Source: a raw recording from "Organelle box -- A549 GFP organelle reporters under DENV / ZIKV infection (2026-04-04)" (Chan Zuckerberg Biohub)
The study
Live A549 human lung adenocarcinoma cells, each well carrying one GFP-tagged organelle marker (LAMP1, GOLGA2, NCLN, EDC4, PNPLA2, RPL36 or PEX3), were imaged every 6 h on a spinning-disk confocal, uninfected or infected with Dengue or Zika virus. The GOLGA2 line has two wells per condition, 18 fields per condition; fields of one well may overlap and are not independent replicates.

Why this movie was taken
It is one field of many, from Dengue well B2, not chosen for what it shows, so it may be uneventful. Left: GFP-tagged GOLGA2, a Golgi marker, as a maximum projection that may not span the whole cell depth, reduced in size, gamma 0.7, fixed contrast; the brightest parts can saturate. Right: label-free phase, one plane, reconstructed from brightfield. Scale 0.352 µm per pixel. Only 5 frames, at 0, 6, 12, 18 and 24 h after the first; filming began a few hours after virus was added, dose not given. No channel reports which cells are infected. Cells can move, divide or detach unseen between frames. Bleaching, drift and focus are uncorrected.

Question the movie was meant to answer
Do the GOLGA2 signal and the cells' appearance in phase change over 24 h in a Dengue-infected well, and if so how and in which cells, compared with uninfected and Zika wells?

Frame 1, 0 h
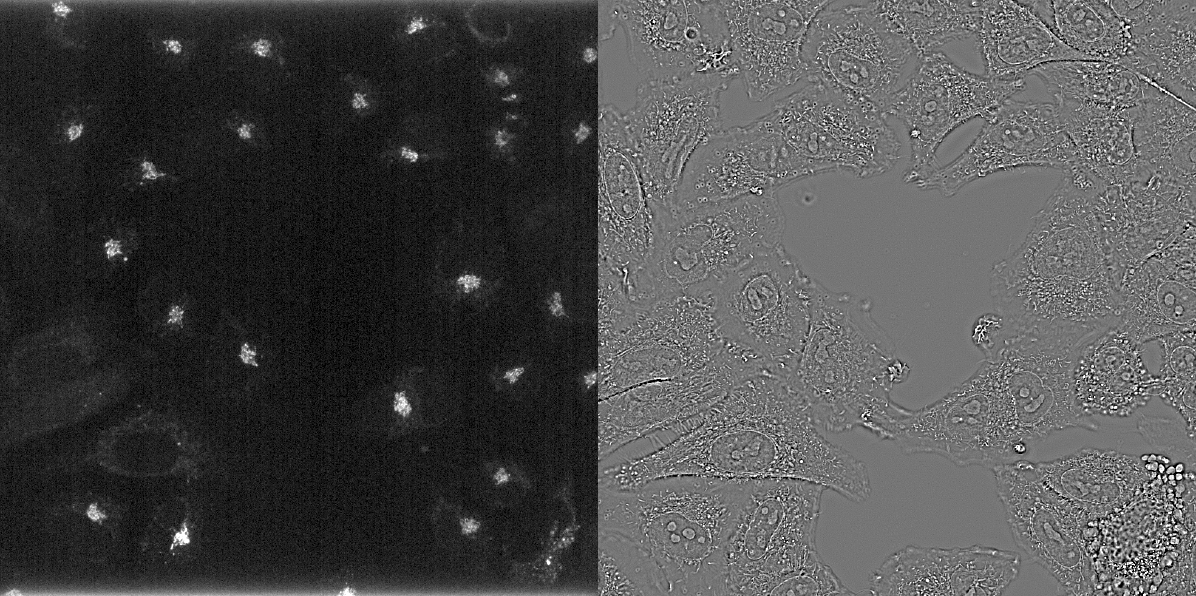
These A549 lung epithelial cells carry GFP-tagged GOLGA2 (GM130), a matrix protein on the cis face of the Golgi that helps tether vesicles arriving from the ER and link stacks into a ribbon. In interphase cells, dynein normally gathers that ribbon along microtubules near the centrosome. Dengue depends on this pathway: in other work, it replicates on remodelled ER membranes, and its new particles travel through the Golgi, where furin cleaves prM. The experiment asks whether infection disperses, compacts or dims the Golgi, and whether cells sicken.

A few hours after virus addition, most cells keep an intact-looking Golgi: one compact, granular GOLGA2 cluster, consistent with a ribbon gathered beside the nucleus. Several differ. One large, well-spread cell has only faint, diffuse signal around a dark nucleus with a few puncta; two neighbours beside it, one of them spindle-shaped, and a cell at the upper edge also show a dim haze or rim and no cluster. Similar dim cells occur in uninfected wells, so low tag expression or autofluorescence is likelier than a Golgi dispersed by virus. Phase shows mostly flat, adherent cells with clear nuclei and nucleoli around open gaps in the layer. One body near the lower right is packed with vesicles and has scattered GOLGA2 signal, so it is probably a dying or heavily vacuolated cell. Neither oddity can be attributed to Dengue, because infection is unmarked and this is already after exposure.

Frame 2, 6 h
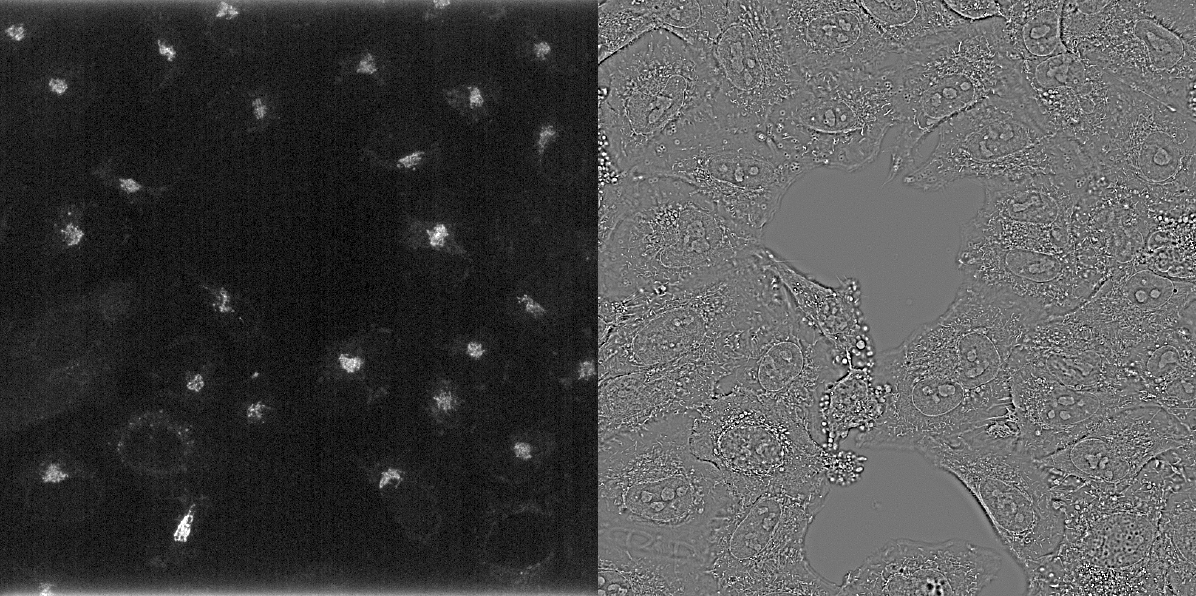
Most of these cells still keep a gathered Golgi 6 h later, so there is no field-wide GOLGA2 dispersal. Clusters have moved and changed outline, a few looser or more curved, which is within the ordinary range for ribbons remodelling in motile cells. The right-hand sheet has spread into the open gaps, cutting the bare area from roughly 6,800 to 4,200 µm², so those cells remain adherent and migratory.

The changes are confined to individual cells. The large, dim cell noted earlier has probably contracted: a smaller cell now lies at its place, crowded with refractile granules, and its weak signal forms puncta ringing the nucleus. That favours dispersed Golgi elements, though stress vesicles or autofluorescence remain possible. Between the gaps, a thin, strongly contrasted cell and its rounded, blebby neighbour look retracted or dying; the thin cell's Golgi is stretched and broken up, while a cluster at the blebby cell is still compact. The vesicle-packed body's refractile rim has gone. In its place lies a flat cell with a dotted nucleus, coarse granules and only a faint GOLGA2 rim, so either that cell has flattened again or debris over it has washed off. Another dark-edged, granular cell lies at the right edge. Dengue, ordinary turnover or culture stress could each explain these cells.

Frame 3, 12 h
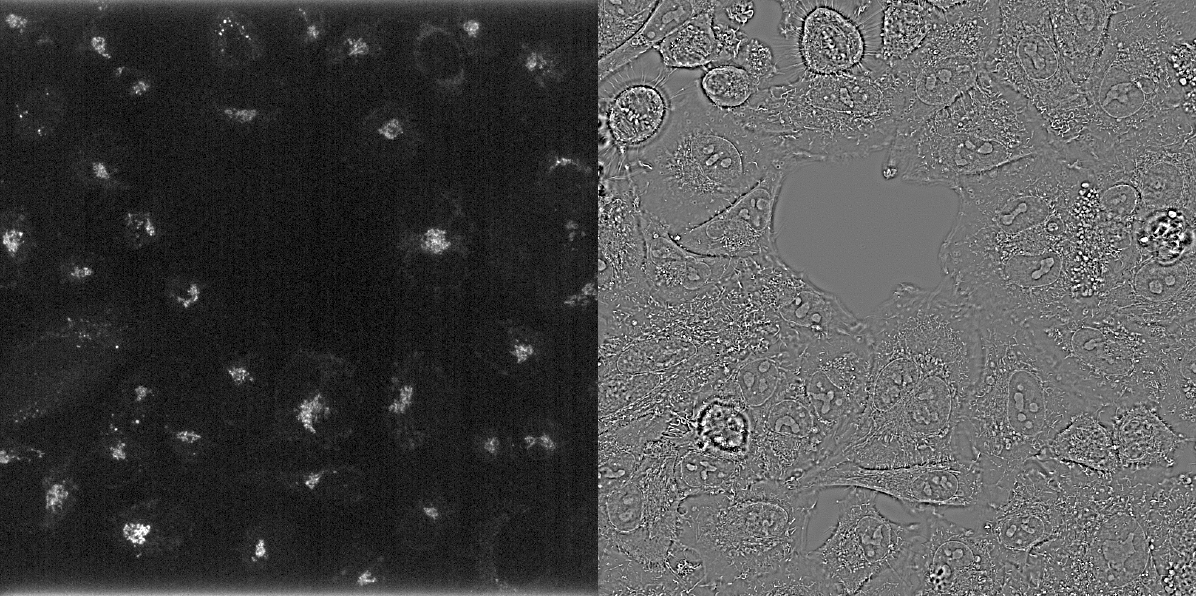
Most cells still rebuild or keep a gathered Golgi at 12 h, so GOLGA2 shows no field-wide dispersal; a few ribbons are more open or crescent-shaped. The sheet keeps spreading: cells now bridge the strip between the gaps, where the retracted pair has gone, and have nearly closed the lower gap.

The clearest change is rounding. At the upper left, several cells have drawn in, leaving radial retraction fibres, and the two roundest hold only scattered GOLGA2 puncta. Both show a band of dense bodies across the middle and no clear nuclear outline or nucleoli, as a cell near metaphase would. Mitosis is therefore the likely cause: CDK1 phosphorylates GM130 and helps break down the ribbon (PMC6754406). Phase does not identify chromosomes, so early detachment or infection stress remains possible. A smaller oval cell beside them keeps a compact Golgi and need not be mitotic. Two small neighbouring cells at lower right, one with a compact Golgi and one with a two-lobed Golgi, may be recent daughters.

Near the earlier perinuclear-ring cell, a shrunken, dark-edged body holds a few bright puncta, perhaps that cell dying. The dark, vesicle-filled body by the right edge, where a granular cell already lay at 6 h, also looks moribund. Damage remains patchy and cannot be assigned to Dengue.

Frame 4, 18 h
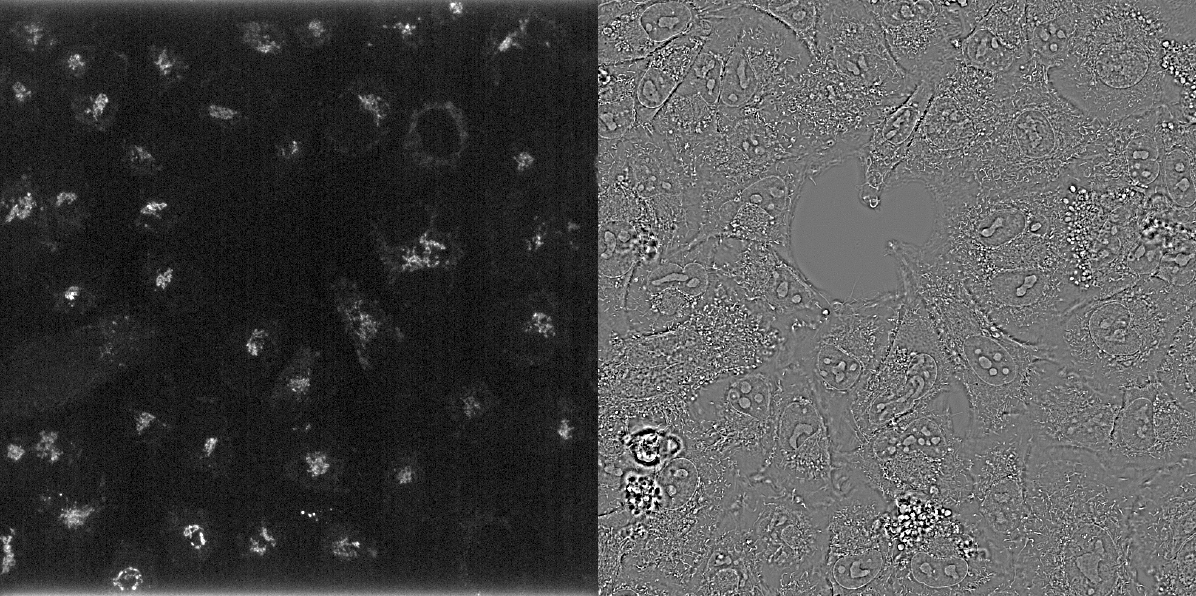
Most cells still hold a gathered Golgi at 18 h. The rounded cells at the upper left have been replaced by flat, spread cells with compact GOLGA2 clusters and no retraction fibres. That favours mitosis over early death: after division, GM130 is dephosphorylated and the ribbon reassembles. However, the cells were not followed between frames, so detachment and replacement by neighbours remains possible.

The sheet continues to close: the lower gap is gone, and narrow cells reach into the remaining gap from opposite sides, leaving about 1,300 of the 2,300 µm² bare at 12 h. In the cell reaching up from below, GOLGA2 forms a long, loose network lying between the nucleus and the gap, as expected of a Golgi oriented toward the leading edge and stretched with the cell. To the right of the gap, a cluster that was compact at 12 h has opened into the widest branching network in the field. Two clusters at the bottom edge are open rings, which could be ordinary ribbon geometry or early remodelling.

One upper-right cell has a diffuse perinuclear rim instead of a cluster; similar rims lay nearby at 0 and 12 h, so this is probably a persistent state that was present from the start. Vesicle-packed or dark-edged bodies remain scattered, one at the bottom beside a few bright puncta. Such sporadic damage still cannot be assigned to Dengue.

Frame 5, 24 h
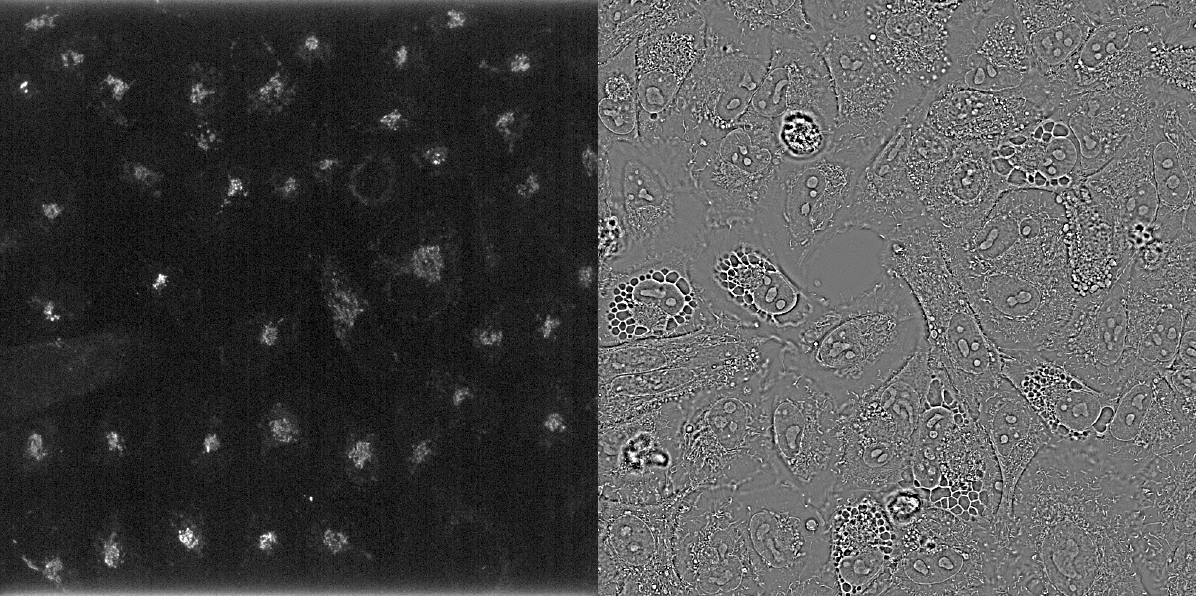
A subset of cells has become strongly vacuolated between 18 and 24 h, the clearest change so far. Six scattered cells now have tightly packed vacuoles, mostly 2–5 µm wide, crowding the cytoplasm around nuclei whose nucleoli remain visible, so they look stressed but not yet disintegrated. One at left, recognisable by its long nucleolus, was flat with only fine granules at 18 h, so the swelling took under 6 h. In other work, Zika swells ER-derived compartments this way (PMC6971992); swollen endolysosomes or macropinosomes are alternatives. No cell in two uninfected fields is packed like this at the same time, while a second field from this Dengue well shows it too. That makes infection the leading explanation, but without an infection marker it is not proof.

The vacuoles carry no evident GOLGA2, and each of these cells keeps a GOLGA2 cluster. At left, one cluster has become smaller and brighter, perhaps squeezed by the vacuoles; the other has loosened into a few bright grains. Swelling therefore does not require Golgi dispersal. Elsewhere, most Golgi remain compact: the cluster right of the gap has regathered and a bottom-edge ring now looks filled in, both favouring reversible remodelling. The elongated cell's network stays loose, and the faint perinuclear-rim state persists, dimmer. The remaining gap shrinks to about 370 µm² as neighbours spread, while a few dark, condensed bodies indicate continuing sporadic death.

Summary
GM130 (GOLGA2) sits on the cis-Golgi, where it helps tether incoming vesicles and link stacks into a ribbon that dynein normally gathers near the centrosome. Most cells in this field kept a gathered Golgi from 0 to 24 h, with individual ribbons loosening or opening into crescents and rings and some regathering, as expected of migrating cells. Meanwhile the epithelium spread, and bare area fell from about 6,800 to under 500 µm²: the lower gap was nearly closed at 12 h and gone at 18 h, and only a small opening remained above it at 24 h. At 12 h, several upper-left cells were rounded, with retraction fibres; the two roundest held scattered GOLGA2 puncta and a central band like a metaphase plate. By 18 h, flat cells with gathered Golgi occupied that area, which favours mitosis and ribbon reassembly, though cells were not tracked. Uninfected wells contain similar rounded cells with fibres, one clearly holding GOLGA2 puncta. Retracted or condensed bodies appeared sporadically throughout. Between 18 and 24 h, six scattered cells became packed with 2–5 µm vacuoles yet kept visible nuclei and a GOLGA2 cluster, so vacuole swelling did not require Golgi dispersal.

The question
This movie answers the question partly. GOLGA2 shows no field-wide dispersal: the typical cluster radius was 2.8 µm at 0 h, at most about 3.3 µm at 12 h, and 2.6 µm at 24 h. Cluster brightness fell by about a quarter, but it also fell in one uninfected field (by about a fifth) and rose in the other, so the fall cannot be assigned to Dengue. Cells with only a dim rim or haze were present at 0 h and also occur in uninfected wells. Phase does change: six cells are strongly vacuolated at 24 h and none at 18 h. A second field of this well shows several such cells at 24 h and none at 18 h; one field of the other Dengue well has at most a cell with a few large vacuoles; two uninfected fields have none. A Zika field instead shows blebbing, condensed bodies and looser, dimmer Golgi (radius 2.7 to 3.5 µm), with no comparable honeycomb cells. Progressing Dengue infection is thus the leading explanation for the vacuoles, but infected cells are unmarked, the effect is clear in only one Dengue well, and a few fields cannot give a frequency. In other work, Dengue and Zika expanded GM130 staining in BHK-21 and Vero cells at 48 h (PMC8648732), so 24 h in A549 may be too early for it.

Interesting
1. The vacuoles are tightly packed, lack evident GOLGA2 and surround intact-looking nuclei. They could be swollen ER, as in the paraptosis-like death described for Zika (PMC6971992), or endolysosomes or macropinosomes. I am confident of the vacuolation and of its absence from the uninfected fields viewed, but not of its origin or cause. Stain for viral NS3 or E with ER and LAMP1 markers, add fluid-phase dextran, and compare counts across all wells.

2. A diffuse perinuclear rim without a Golgi cluster appears in the upper-right region at 0, 12, 18 and 24 h, around a nucleus in a flat, healthy-looking cell at the later times. Uninfected wells show the same rims, so low tag expression with background or ER signal is likelier than a viral effect. Recurrence is clear, but whether it is one cell is only probable. Track more often and stain endogenous GM130, giantin and a viral antigen.

3. The elongated cell below the gap has a loose, extended GOLGA2 network at 18 and 24 h, lying between its nucleus and the gap. Migration may stretch the ribbon, or infection may loosen it; I lean toward shape, since a second loose cluster right of the gap regathered within 6 h. Correlate Golgi spread with cell elongation in infected and uninfected cells, using a centrosome marker.

